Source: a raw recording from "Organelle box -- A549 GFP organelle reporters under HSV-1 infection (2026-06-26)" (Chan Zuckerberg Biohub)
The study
The archive films live A549 human lung adenocarcinoma cells, each well carrying one GFP-tagged organelle marker (six in all), uninfected or given mCherry-tagged herpes simplex virus 1 (HSV-1) at MOI 3.

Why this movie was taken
It is one of 32 infected fields (wells B2, C2) filmed with GFP-tagged H2BC21, a chromatin marker; 9 uninfected fields (well A2) are the comparison. This field is from well C2 and was not chosen for what it shows, so it may be uneventful. Top left: H2BC21 GFP, the archive's maximum projection, which may not span the cells' whole depth. Top right: label-free phase, one plane, reconstructed from brightfield. Bottom left: the virus's mCherry, which fills infected cells, one plane. Bottom right: Hoechst (DNA), one plane. Spinning-disk confocal, 0.352 µm per pixel. Seven frames at 0, 3, 6, 9, 12, 15 and 18 h after virus was added; cells can move, divide or detach unseen between frames. Fluorescence is reduced in size, with gamma 0.7 and fixed contrast; the brightest parts can saturate. No correction for bleaching, drift or focus. Fields of one well may overlap and are not independent replicates.

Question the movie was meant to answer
Do chromatin, DNA staining, cell shape and viral mCherry change over 18 h after HSV-1 is added, and if so when and in which cells?

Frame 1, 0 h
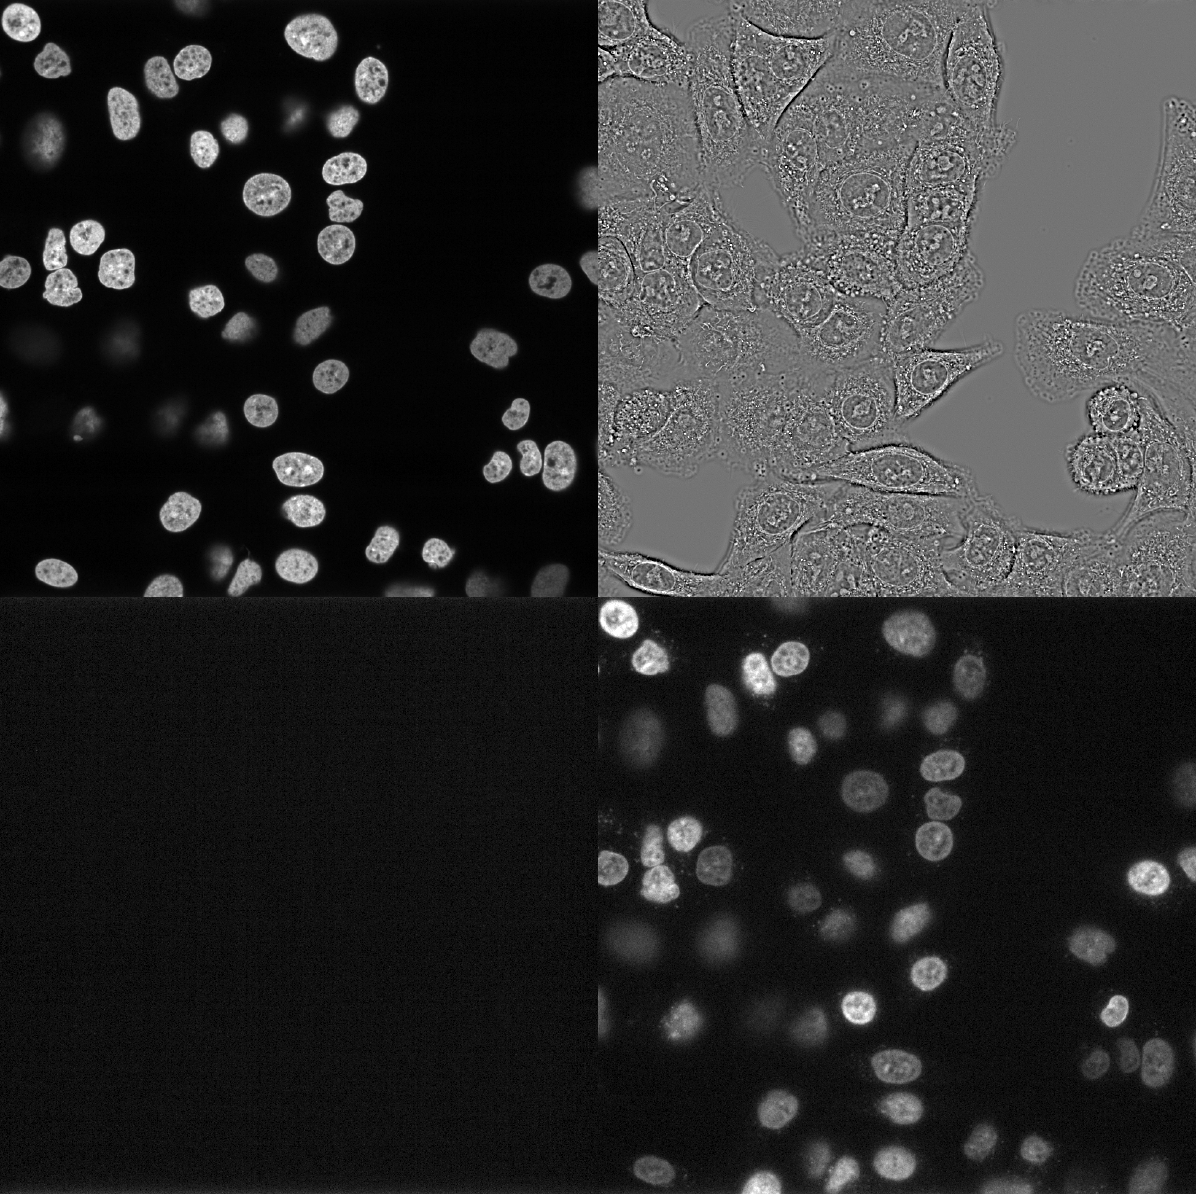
These A549 cells are a lung epithelial line, and HSV-1 has just been added to them. H2BC21-GFP is built into nucleosomes, so it reports how host chromatin is packed, while Hoechst binds DNA, whether host or viral. In other work, HSV-1 capsids dock at nuclear pores and release their genome into the nucleus, where viral replication compartments expand and push host chromatin toward the envelope. The movie can test whether that happens here, in which cells, and how it relates in time to mCherry, which reports viral gene expression rather than entry itself.

At 0 h the cells look like an uninfected interphase population. Most nuclei are smooth ovals with textured chromatin, bright compact foci and dark holes that match the nucleoli seen in phase; a few are lobed or indented, and I see no clear mitotic figures. Hoechst largely follows the histone pattern, and its differences between nuclei probably mix dye uptake, DNA content and focal depth. Several nuclei are blurred because they lie out of focus, so their chromatin cannot be judged. The cells are mostly flat and spread in a layer with open gaps, where edge cells extend thin lamellae; one small cluster beside the largest gap is already rounded, before infection could explain it. No cell shows mCherry, as expected before viral genes are expressed.

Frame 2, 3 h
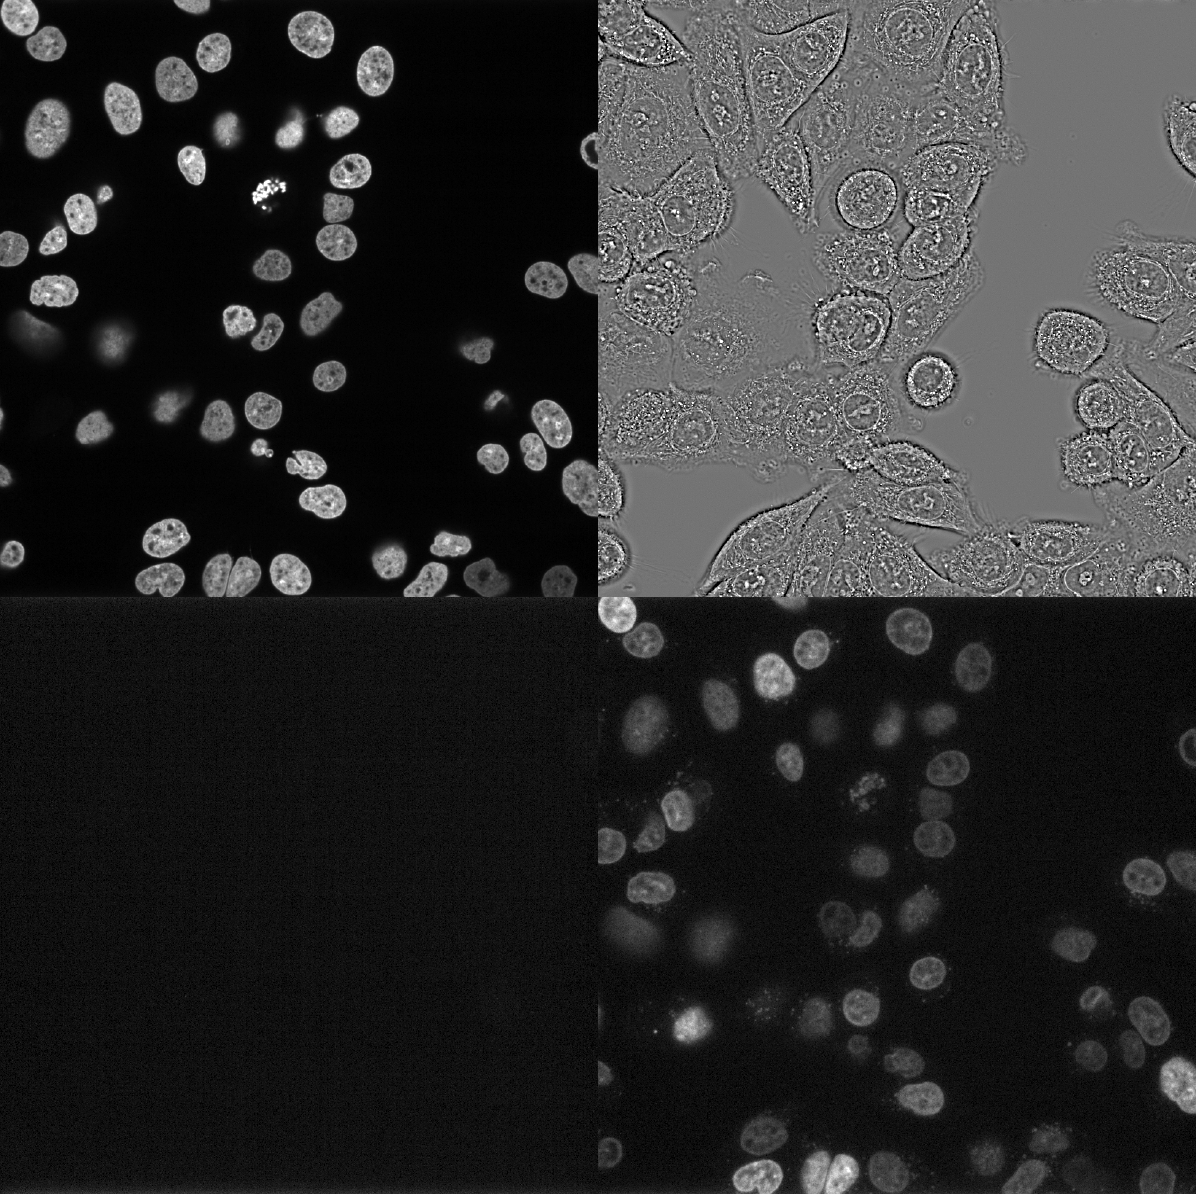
Some cells are retracting and rounding as viral gene expression just begins in at least two. Barely above background, mCherry fills a cell at the field edge whose H2BC21 is already a hollow ring, and a round cell in the small cluster whose Hoechst is already split by voids, so replication compartments have probably formed in both.

The spindle-shaped cell that reached into the large gap and the broad flat cell across from it have pulled in their lamellae. The former keeps an interphase nucleus, so mitosis does not explain its rounding. Uninfected fields of this dataset spread over the same hours, so virus or inoculum is a likelier cause than ordinary edge retraction, although neither cell shows mCherry.

One central cell has probably entered mitosis. Where a large oval nucleus sat at 0 h, a round cell now holds bright H2BC21 clumps matched by Hoechst, like scattered prometaphase chromosomes; apoptotic fragmentation is less likely but possible.

Most nuclei keep their texture. A few have larger dark areas or notches, and enlarged nucleoli could mimic early compartments. Hoechst is dimmer in many nuclei; it also fades in uninfected fields, so this need not be DNA loss.

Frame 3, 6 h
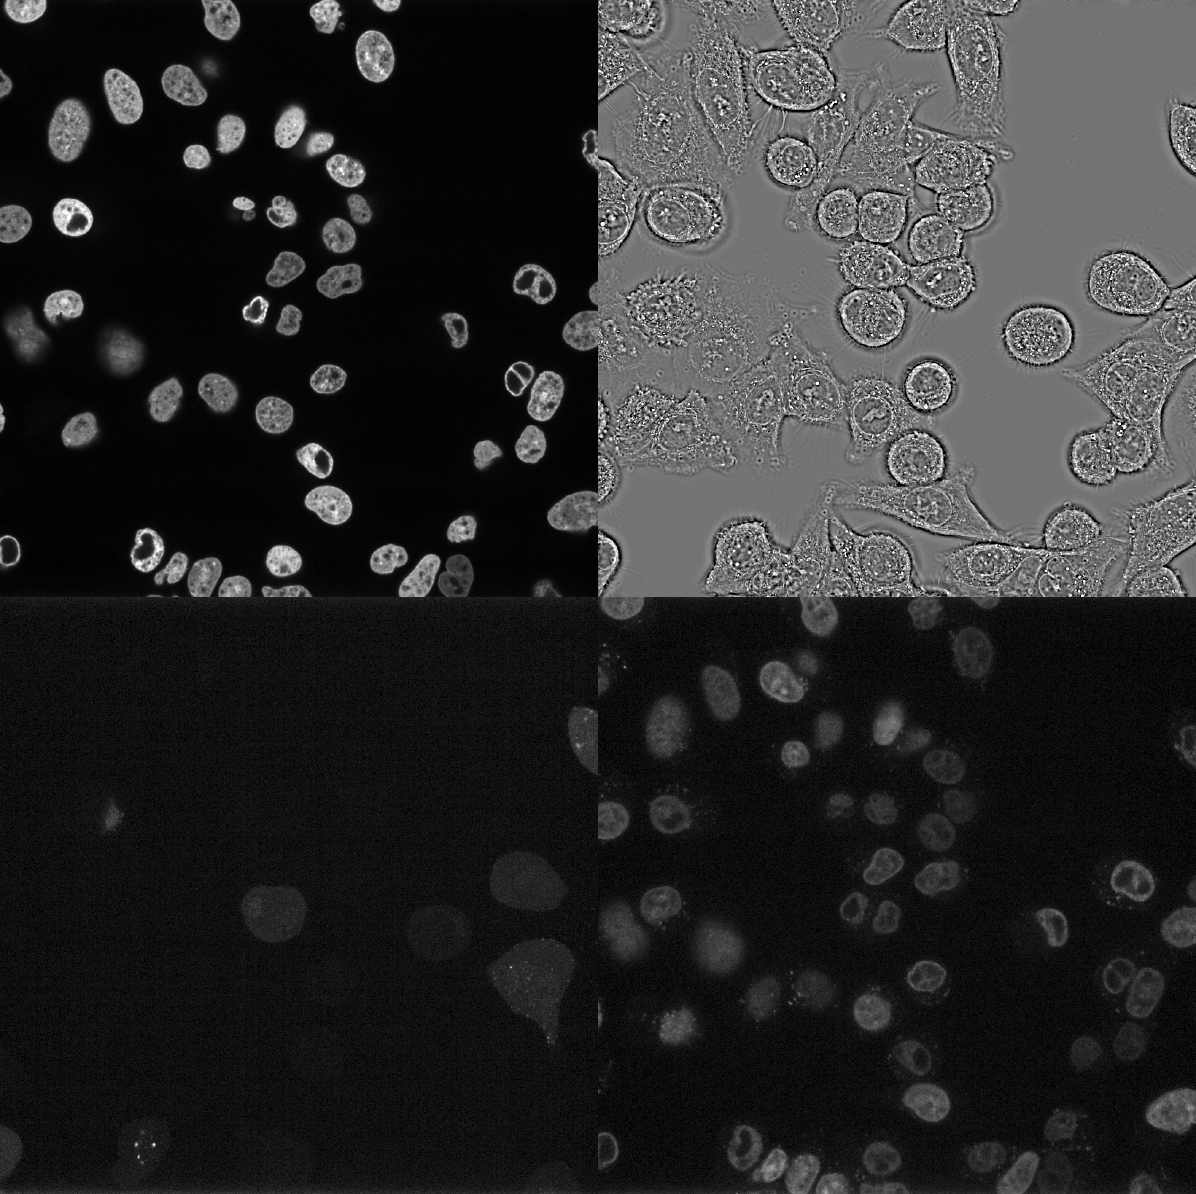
Viral gene expression has become clear, in a minority of cells. Dim mCherry fills about eight, including the two in which it was barely detectable at 3 h, and most have nuclei whose H2BC21 chromatin has been pushed into a rim around one or two large voids, as expected of expanding viral replication compartments. Beside the largest gap, one such nucleus had ordinary texture at 3 h. Hoechst is also low in the clearest voids, so it is mainly reporting displaced host DNA.

Infected cells may also be fusing. The round cell with voids at 3 h and its spread neighbour now share one outline, evenly filled with mCherry, that holds a hollow nucleus beside a still textured one. A rounded central cell also pairs a hollow and a textured nucleus. Alphaherpesviruses can fuse cells (PMC8537622), but tight overlap is possible.

Chromatin clearing can come before strong mCherry: a rounded cell below the centre has a large void with barely any signal.

Rounding has spread, pulling the layer apart, but includes mCherry-negative cells. It may precede detectable reporter or be a bystander response.

Two adjoining round cells now occupy the mitotic cell's position, which favours division over apoptosis; their small, lobed nuclei suggest faulty segregation.

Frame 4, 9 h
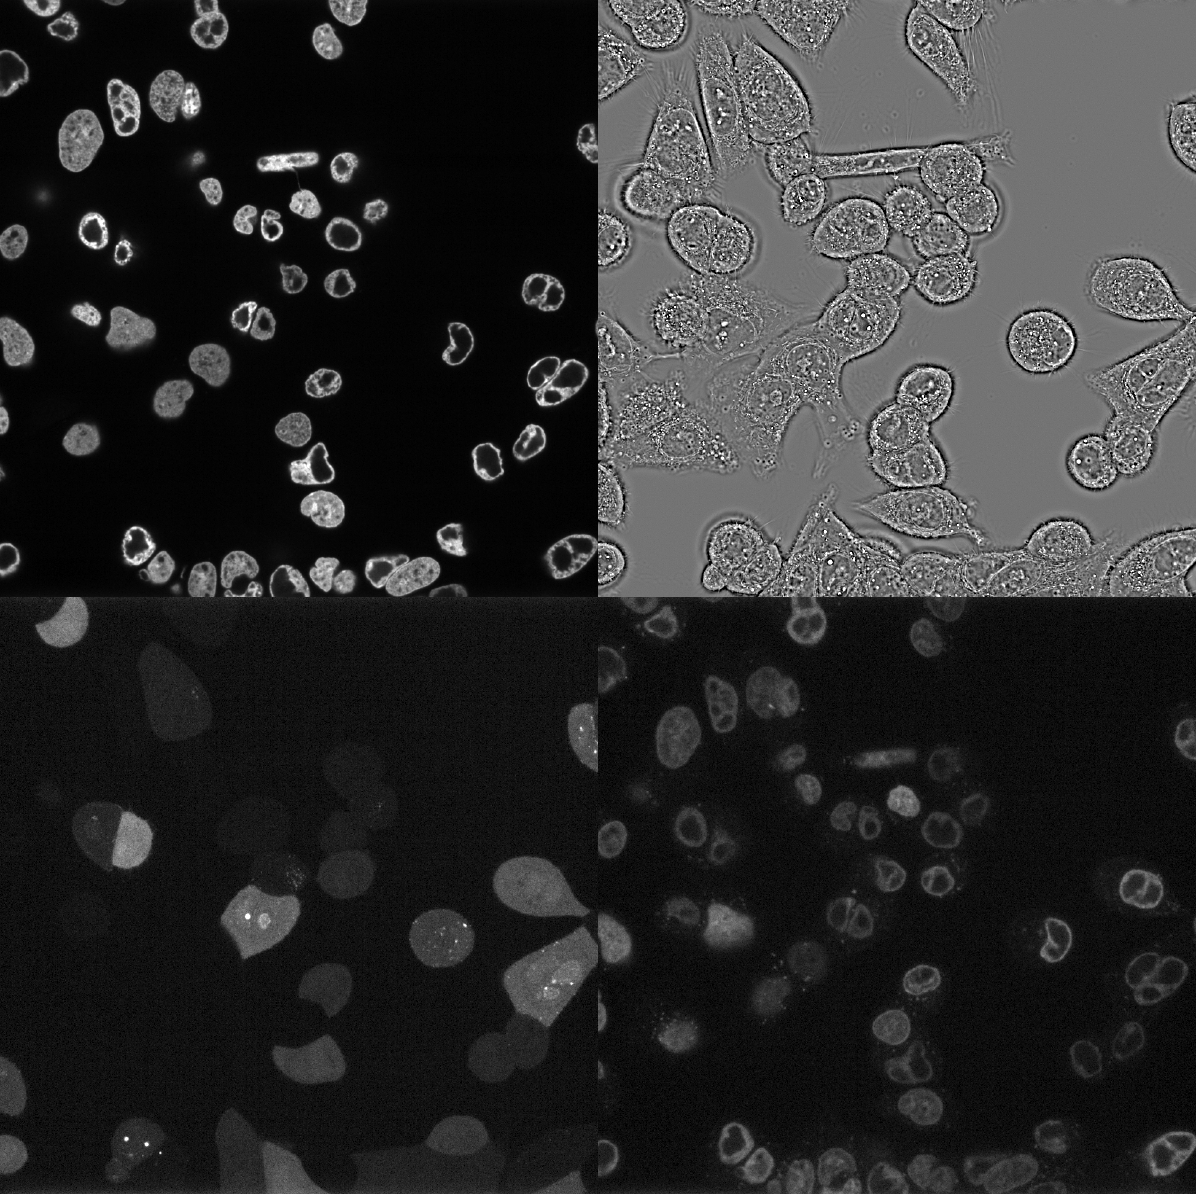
Viral replication has spread to roughly half the nuclei in the field, and host chromatin is being reorganised within one three-hour step. The two small round cells beside the largest gap and a nucleus just above them had textured H2BC21 at 6 h; all three now have thin rims around large voids, with Hoechst also confined mostly to the rims. The upper nucleus lies in the mCherry-filled outline it shares with an already hollow one; the small pair is still only dim. The hollow nucleus below the centre is now in a clearly mCherry-positive cell, yet several dimly positive cells keep textured nuclei, so clearing and reporter have no fixed order.

The mitotic cell's daughters now seem to lie in one rounded outline, evenly filled with faint mCherry, with one nucleus hollow and one textured: incomplete cytokinesis or re-fusion.

mCherry varies sharply between touching cells, probably reflecting differences in infection timing or viral dose. In two bright cells it concentrates inside nuclear voids, perhaps within viral compartments.

A flat central-left group keeps unhollowed nuclei and little or no mCherry, so infection is absent or delayed there. Rounding is not a strict infection marker, since some bright cells remain spread.

A thin chromatin thread joins a newly rod-shaped nucleus to its neighbour, probably a bridge from an earlier faulty division.

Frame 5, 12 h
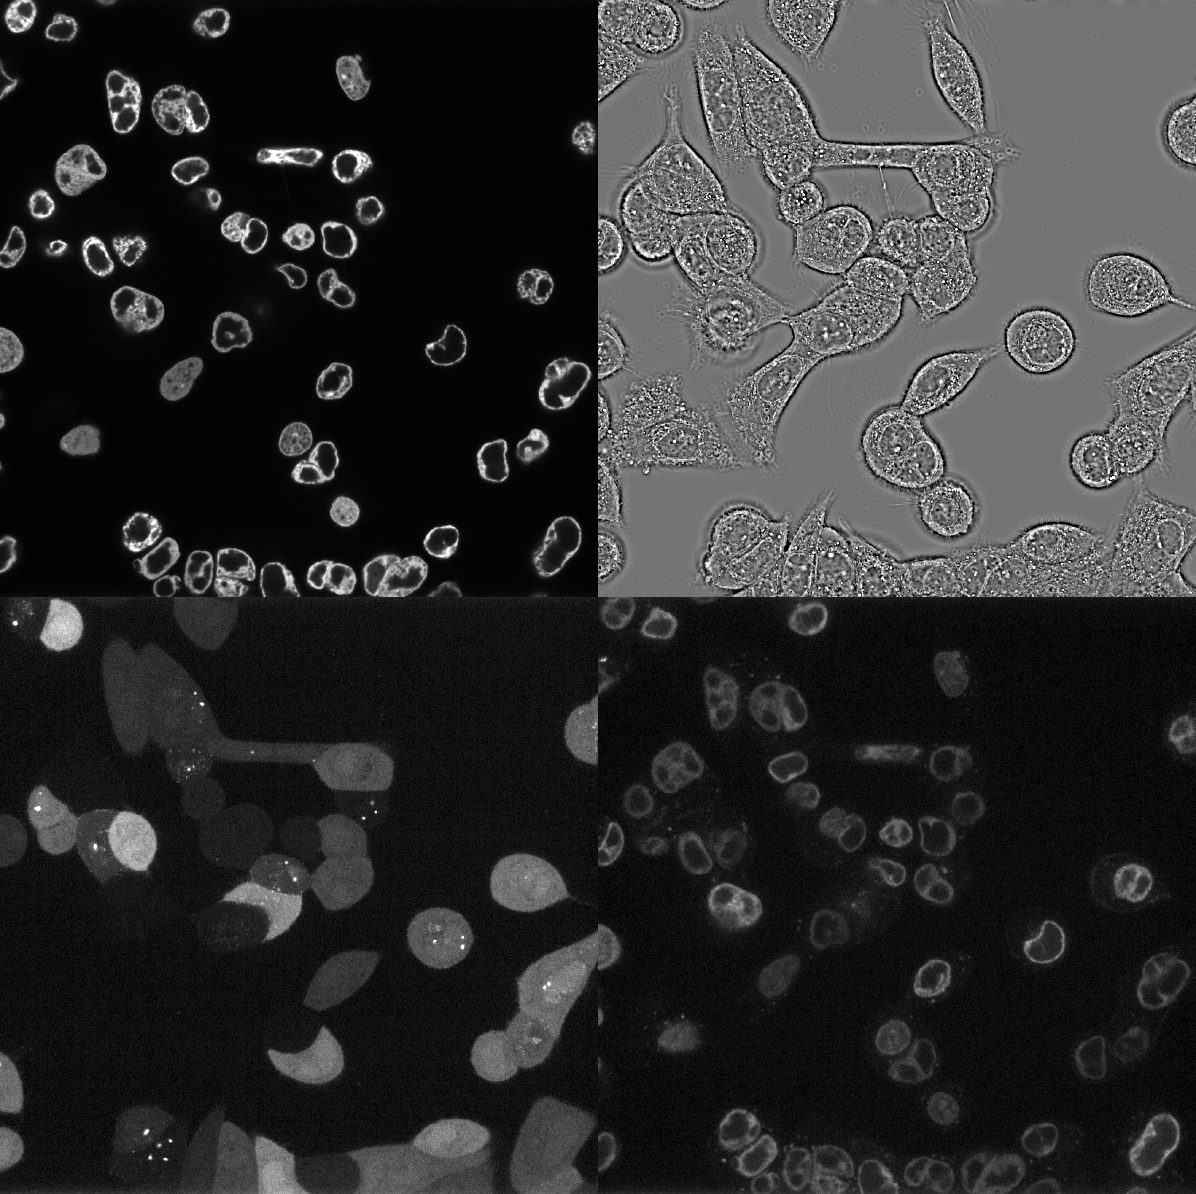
Viral replication has now reached the central-left group that lacked hollow nuclei at 9 h, so infection there was delayed rather than absent, and about two thirds of the field's nuclei are hollow. One large nucleus in the group has opened two voids, and its neighbour has a chromatin rim around a central remnant. mCherry is barely detectable in the first and dim in the second, so clearing is well under way before strong reporter. Two flatter cells nearby keep textured nuclei. The large nucleus toward the upper left and several along the lower edge have also hollowed.

Already infected cells progress too: mCherry has risen in many, and some rims look thinner, probably because compartments keep expanding. The teardrop cell's nucleus instead has ragged, clumped chromatin, perhaps later remodelling or a shifted focal plane.

Shape changes run both ways. The former spindle cell at the largest gap, round from 3 to 9 h, has stretched out again with a hollow nucleus and clear mCherry, so it was not simply detaching. Below the centre, a spread cell has instead rounded, with a smaller but unhollowed nucleus and no clear mCherry, so rounding can precede both signs of infection or occur without them.

The chromatin thread is fainter, while the rod-shaped nucleus is hollowing.

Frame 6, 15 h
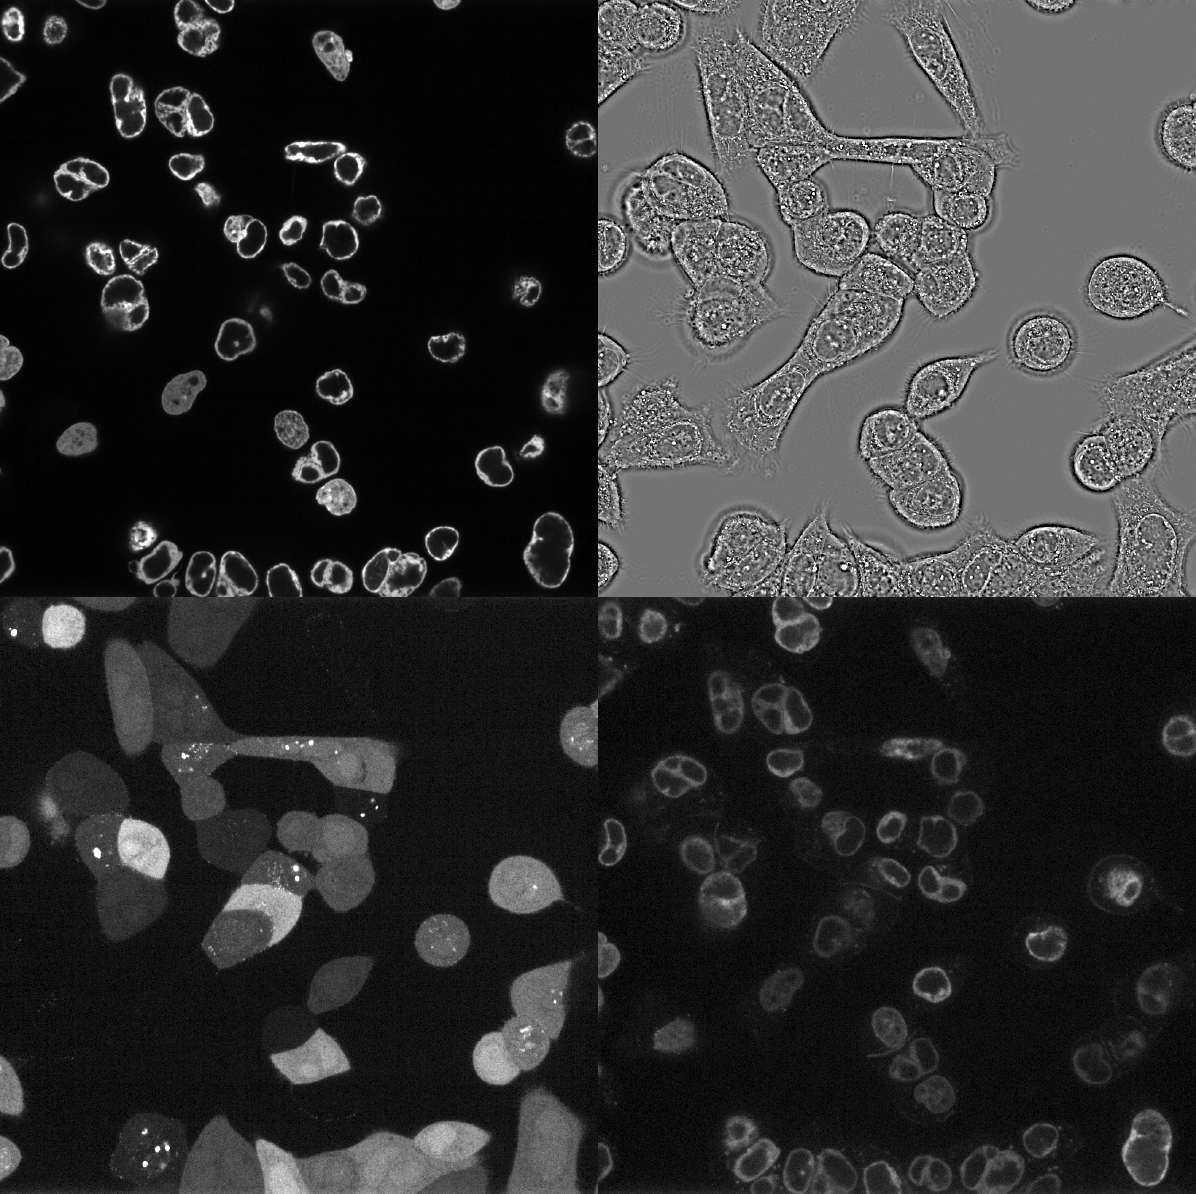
Viral replication keeps advancing on each cell's own clock. In the late central-left group, the large nucleus that opened two voids by 12 h now shows a chromatin rim and a band between them, and mCherry there has gone from barely detectable to clearly dim. The rounded outline over it may belong to the round cell that lay beside it at 9 h, so whether its own cell has rounded is unclear. The large nucleus toward the upper left follows the same order, with voids and only a trace of mCherry at 12 h; now only a rim and thin partitions remain, mCherry is clear and its cell has rounded. The two flatter cells beside the central-left group still keep textured nuclei and no clear mCherry. The spindle cell at the top has opened a dark pocket in its chromatin, with mCherry only in dots along its edge.

The cell below the centre that rounded by 12 h keeps a nucleus with dark spots like those it had while spread, and mCherry only in a dotted outline, so nothing yet marks its rounding as infection. A neighbour turns faintly mCherry-positive while its nucleus is only granular, so full hollowing is not a prerequisite.

Late nuclei diverge: one at the lower right enlarges around an emptier interior, while several others shrink and clump, perhaps as they begin to collapse. Brighter mCherry puncta in some cells are probably aggregates or lysosomal reporter.

